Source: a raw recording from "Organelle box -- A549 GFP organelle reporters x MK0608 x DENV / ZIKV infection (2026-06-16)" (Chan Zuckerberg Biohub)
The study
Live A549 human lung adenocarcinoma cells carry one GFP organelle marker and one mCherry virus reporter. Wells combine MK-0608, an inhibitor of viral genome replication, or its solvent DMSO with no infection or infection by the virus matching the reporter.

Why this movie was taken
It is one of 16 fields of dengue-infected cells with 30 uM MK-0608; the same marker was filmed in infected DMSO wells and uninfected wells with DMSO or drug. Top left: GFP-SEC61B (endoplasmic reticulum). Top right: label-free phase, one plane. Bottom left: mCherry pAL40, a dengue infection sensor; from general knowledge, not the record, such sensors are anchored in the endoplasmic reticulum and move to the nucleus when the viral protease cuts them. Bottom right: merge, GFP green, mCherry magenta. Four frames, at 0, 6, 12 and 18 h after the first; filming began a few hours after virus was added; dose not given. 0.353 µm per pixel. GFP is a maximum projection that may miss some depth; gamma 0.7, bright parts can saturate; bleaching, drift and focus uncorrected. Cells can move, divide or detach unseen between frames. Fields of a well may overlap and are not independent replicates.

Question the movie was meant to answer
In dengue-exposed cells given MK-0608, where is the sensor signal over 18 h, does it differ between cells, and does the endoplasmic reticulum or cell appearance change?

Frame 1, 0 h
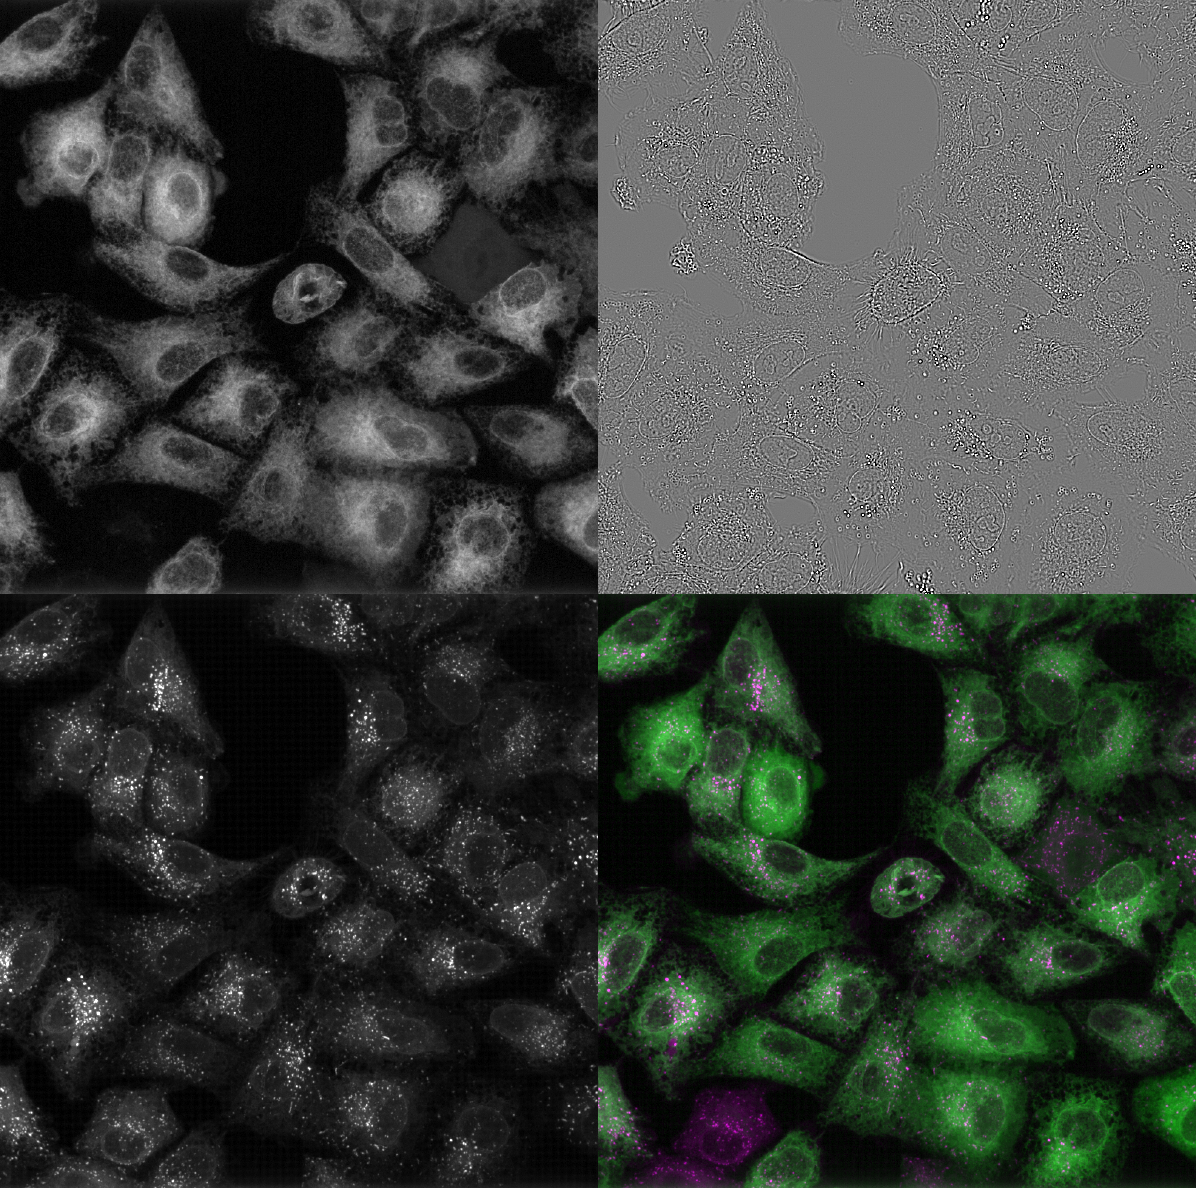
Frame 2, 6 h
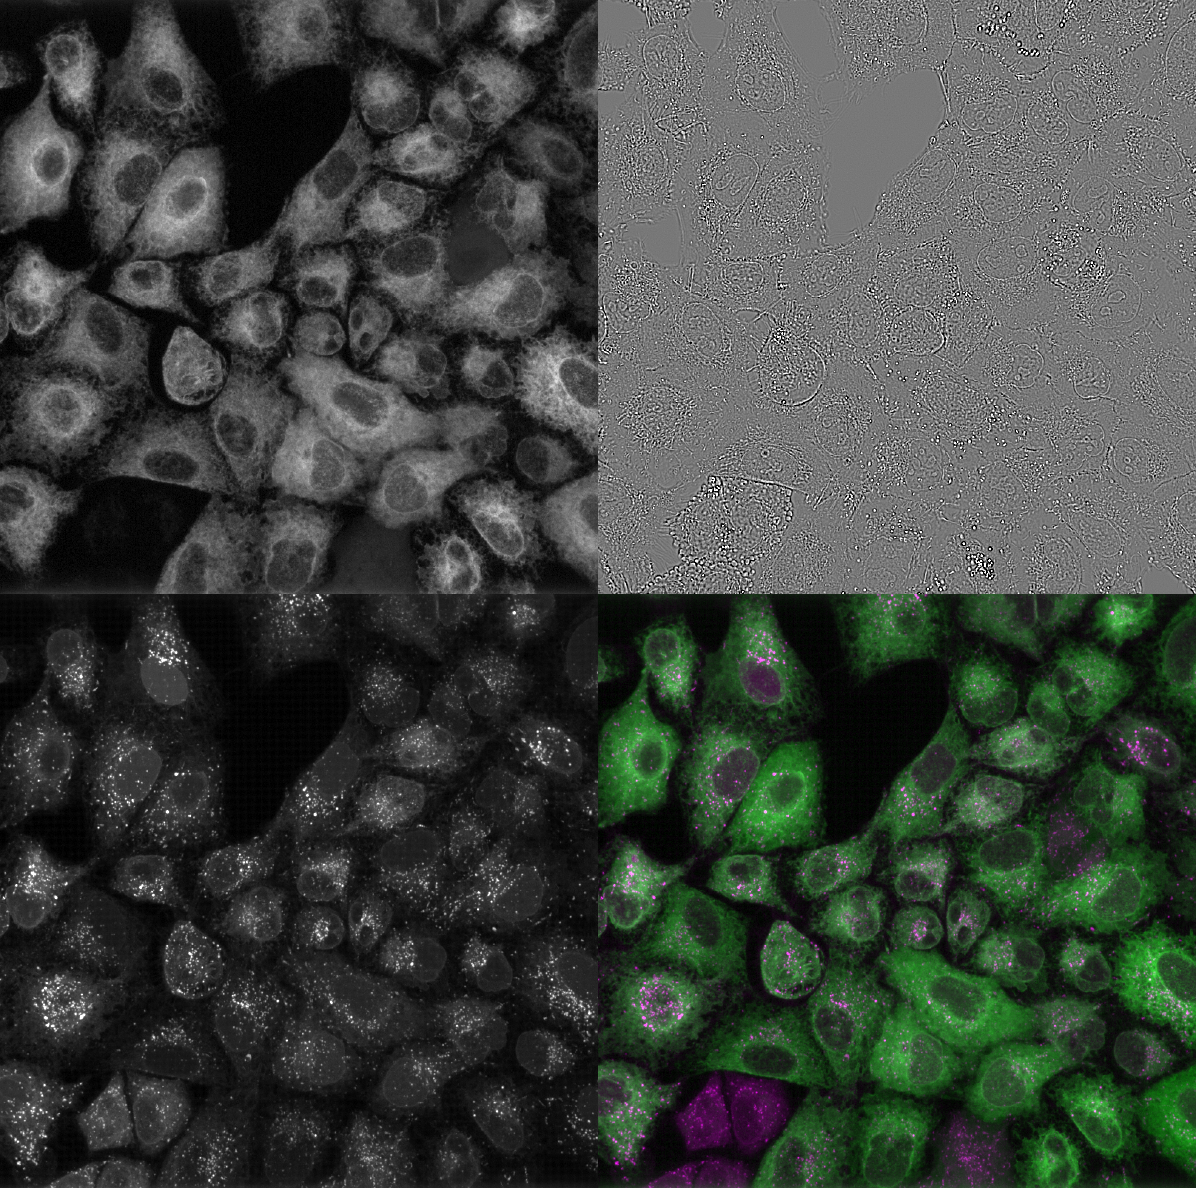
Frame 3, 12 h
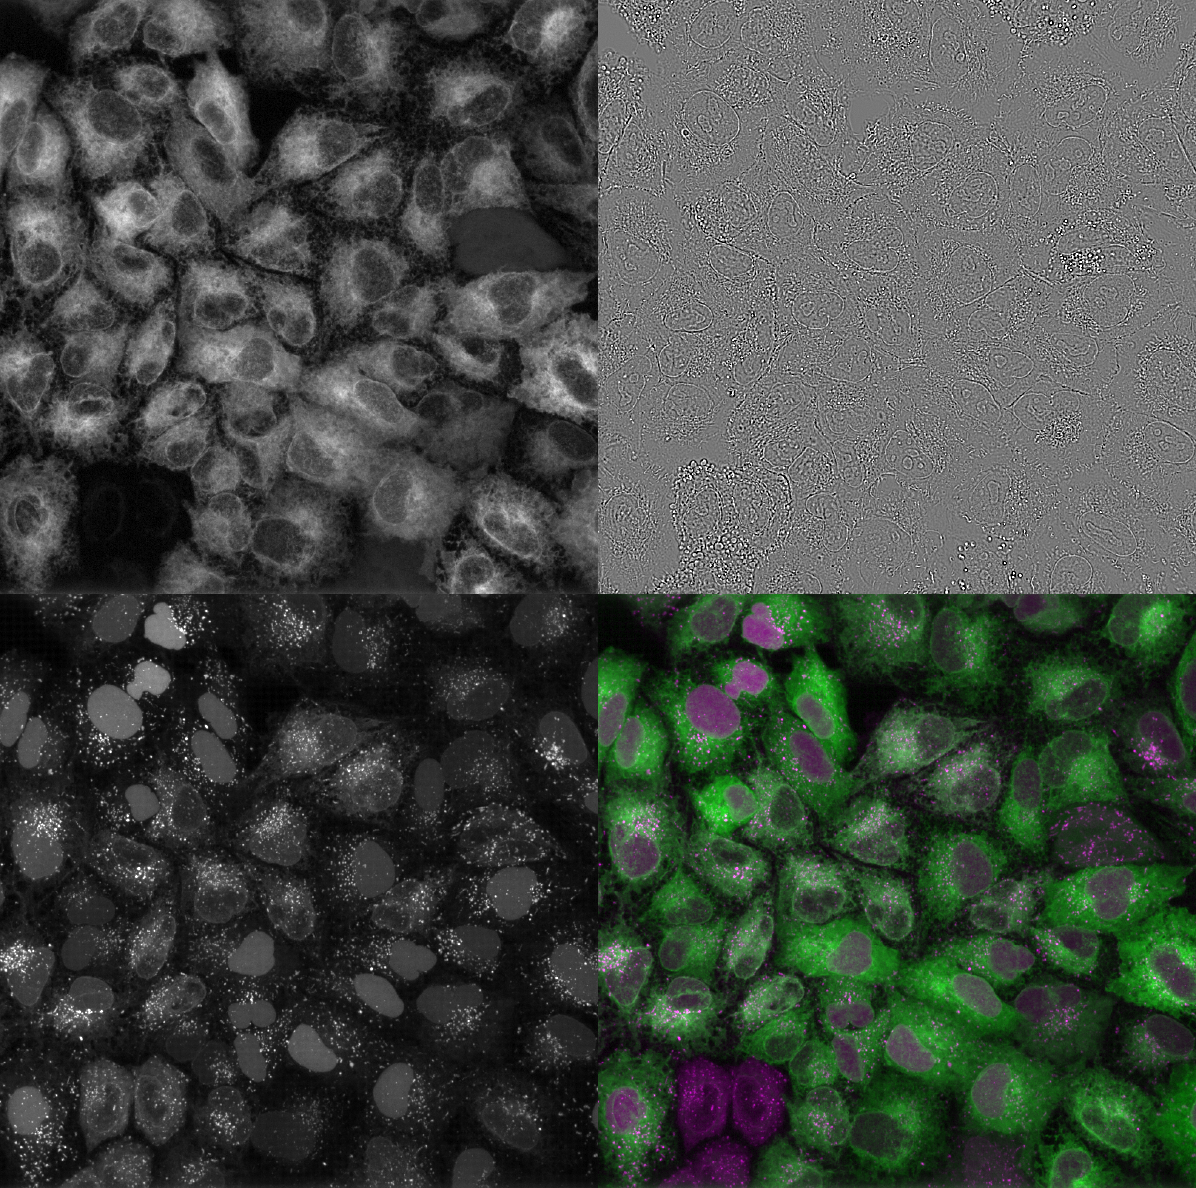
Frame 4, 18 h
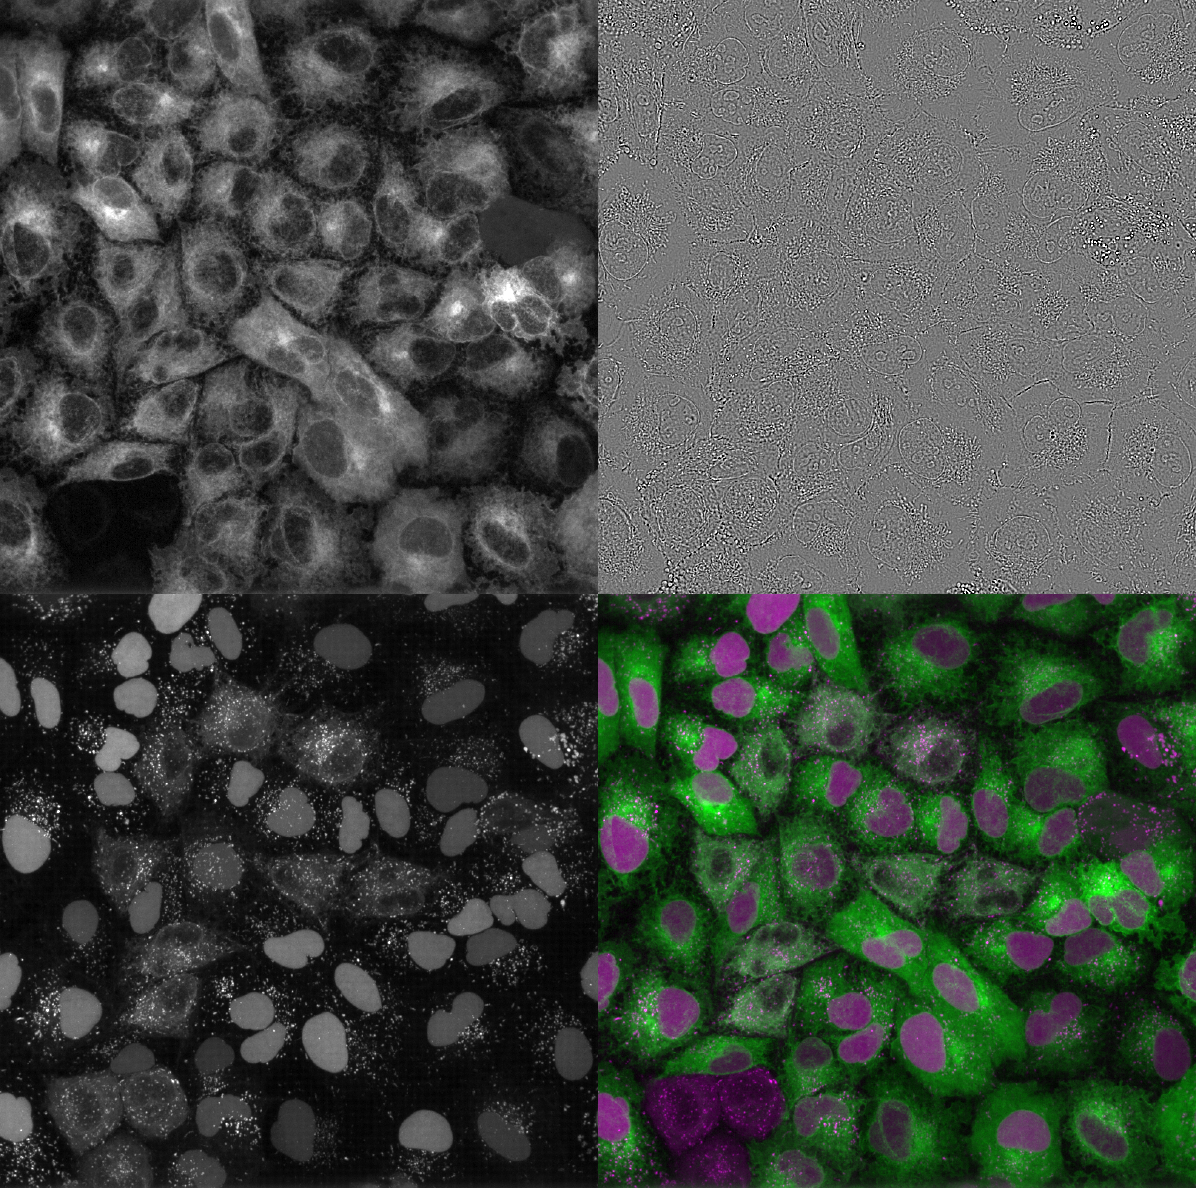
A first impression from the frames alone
Compact juxtanuclear ER patches appear in releasing cells but not in holdouts beside them. Frames: at 18 h several filled cells concentrate GFP-SEC61B in a patch beside an often indented nucleus, while unfilled neighbours stay netlike. Established: flaviviruses remodel ER into perinuclear replication compartments. Inference: patches under a polymerase inhibitor may mark cells where replication broke through, or show that viral membrane proteins alone can gather ER. They could therefore separate partial replication from release driven only by incoming genomes.

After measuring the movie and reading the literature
Fewer ER clumps in drug-treated dengue-exposed cells
In dengue-exposed cells given a viral polymerase inhibitor, most counted cells had the infection sensor in the nucleus at 18 h, but only 22 of 106 of these had a clear lump of endoplasmic reticulum beside the nucleus, against 37 of 50 in one field of infected cells without the drug.

The reader's claim is partly right at 18 h and not supported at 12 h. At 18 h, 12 of 43 sensor-releasing cells in the main movie and 0 of 7 holdouts have a clear juxtanuclear ER patch. The graded contrast differs (p=0.00024), but the counts do not (Fisher p=0.17), and 31 of 43 releasing cells have no clear patch. At 12 h the groups do not differ (3/34 and 2/9). Pooling three drug-treated fields gives 22 of 106 and 1 of 21 (Fisher p=0.12). Some of the gap comes from holdouts being flatter than uninfected cells, and contrast falls with GFP level, which is higher in holdouts.

Controls show what the patches probably are. In one infected DMSO field, 37 of 50 filled cells carry a bright ER mass, often in a lobed nucleus. In two uninfected fields 4 of 79 pass the threshold set from those same cells; soft brightening and indented nuclei are common, so indentation is no evidence. D1_6 repeats the graded difference; D1_8 does not, with two unfilled cells.

I read the clear patches as the known gathering of ER by flavivirus proteins, rarer in the drug well. Dengue and Zika collect ER beside the nucleus, and Zika non-structural proteins alone can do it (PMC10754076). A dengue sensor with an ER marker already gave a per-cell correlation (PMC9640912). TBEV proteins remodel ER without RNA replication (PMC6714791). Patches therefore cannot separate replication breakthrough from protein made on incoming genomes; no stain or replication-dead control exists here.

What I did not find in print is the comparison under a polymerase inhibitor. At intermediate nuclear sensor (0.15-0.35), 15 of 64 drug-well cells at 18 h are patched, against 23 of 34 DMSO cells at 12 h, with all three drug fields lower. Against this, at the highest sensor level drug and DMSO cells at 18 h are alike (5/10 and 3/7). Hand-matched cells are mixed: two nuclei were bright before patching, but two cells had raised contrast while still dim, and one holdout lost its patch without release. The order of release and gathering is therefore open, and a simple delay could explain the whole.

Limits: one well per condition, non-blind picking, cells within fields not independent, possible field overlap, a maximum projection that cannot be tested without z-stacks, and release time known only to within 6 h.

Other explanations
1. Ordinary juxtanuclear ER, cell shape or GFP level. Uninfected cells show soft central brightening and indented nuclei, and contrast depends on GFP level. Probably explains weak patches, the 12 h cases and some of the holdout gap; does not explain C1_11. About 20% for the clear drug-well patches.
2. Delay only: the drug well is the DMSO well some hours earlier. At nuclear mCherry 0.15-0.25 and 0.25-0.35, drug 18 h is below DMSO 12 h (2.28 v 3.01; 2.32 v 3.98), but release may have been up to 6 h more recent in the drug well. Against decoupling: at 0.35-0.6 drug and DMSO at 18 h are equal (2.92 v 2.78, p=0.81; 5/10 and 3/7 patched), and the lowest bin against DMSO 12 h is unclear by contrast (p=0.27). About 40% as contributor.
3. Proteins from incoming genomes alone gather ER. Possible given plasmid and inducible systems; not separable here from residual replication. About 20%, overlapping with the best explanation.
4. Drug alone: uninfected + MK-0608 1/44 above threshold, beside a very bright cell. About 2%.
5. Sensor artefact: C1_11 cells in an mCherry-dark area also have patches. About 2%.
6. Projection or display: a maximum projection shows the brightest plane, so rounder or lobed cells could look more concentrated; scaling saturates about 0.05% of pixels, which would lower, not raise, contrast. Same processing in all conditions makes it an unlikely source of the DMSO-drug gap, but z-stacks are not available to test it. About 5%.

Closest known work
NEAREST, opened: PMC10754076 (passages). Zika and dengue concentrate ER in perinuclear main replication compartments; Zika NS1-5 from plasmid makes converging ER clusters; bortezomib and a FASN inhibitor hinder them. Differs: mostly Zika in HeLa, and no nucleoside polymerase inhibitor or protease sensor in the passages read.
NEAREST ASSAY, opened: PMC9640912 (passages). Live dengue sensor plus ER marker; translocation from about 8 h; per-cell correlation of nuclear reporter with perinuclear ER. Differs: U2OS, luminal marker, no inhibitor in the passages read.
PMC6714791 (passages): TBEV NS1-NS4B without RNA replication gives infection-like ER dilation and vesicles.
PMC11271582 (passages): NS4B inhibitors block dengue vesicle packets in replication-independent expression.
PMC11915877 (listing only): JEV NS1 concentrates ER. PMC4862633 (listing only): 7DMA, the same compound as MK-0608 by established knowledge, inhibits Zika.
LEFT AS NEW: the per-cell sensor and ER comparison under a polymerase inhibitor in A549 cells.

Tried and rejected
Automatic nucleus segmentation failed on unfilled cells; nuclei were hand-picked, not blind. Ratio >1.5 with floor 0.06 checks of 79 uninfected cells filled; floors of 0.125 and 0.205 leave 2 and 0, with the same direction of result. Peaks above a loose ratio of 2 do not separate conditions (46 main, 42 and 35 uninfected). Nuclear indentation is not specific.

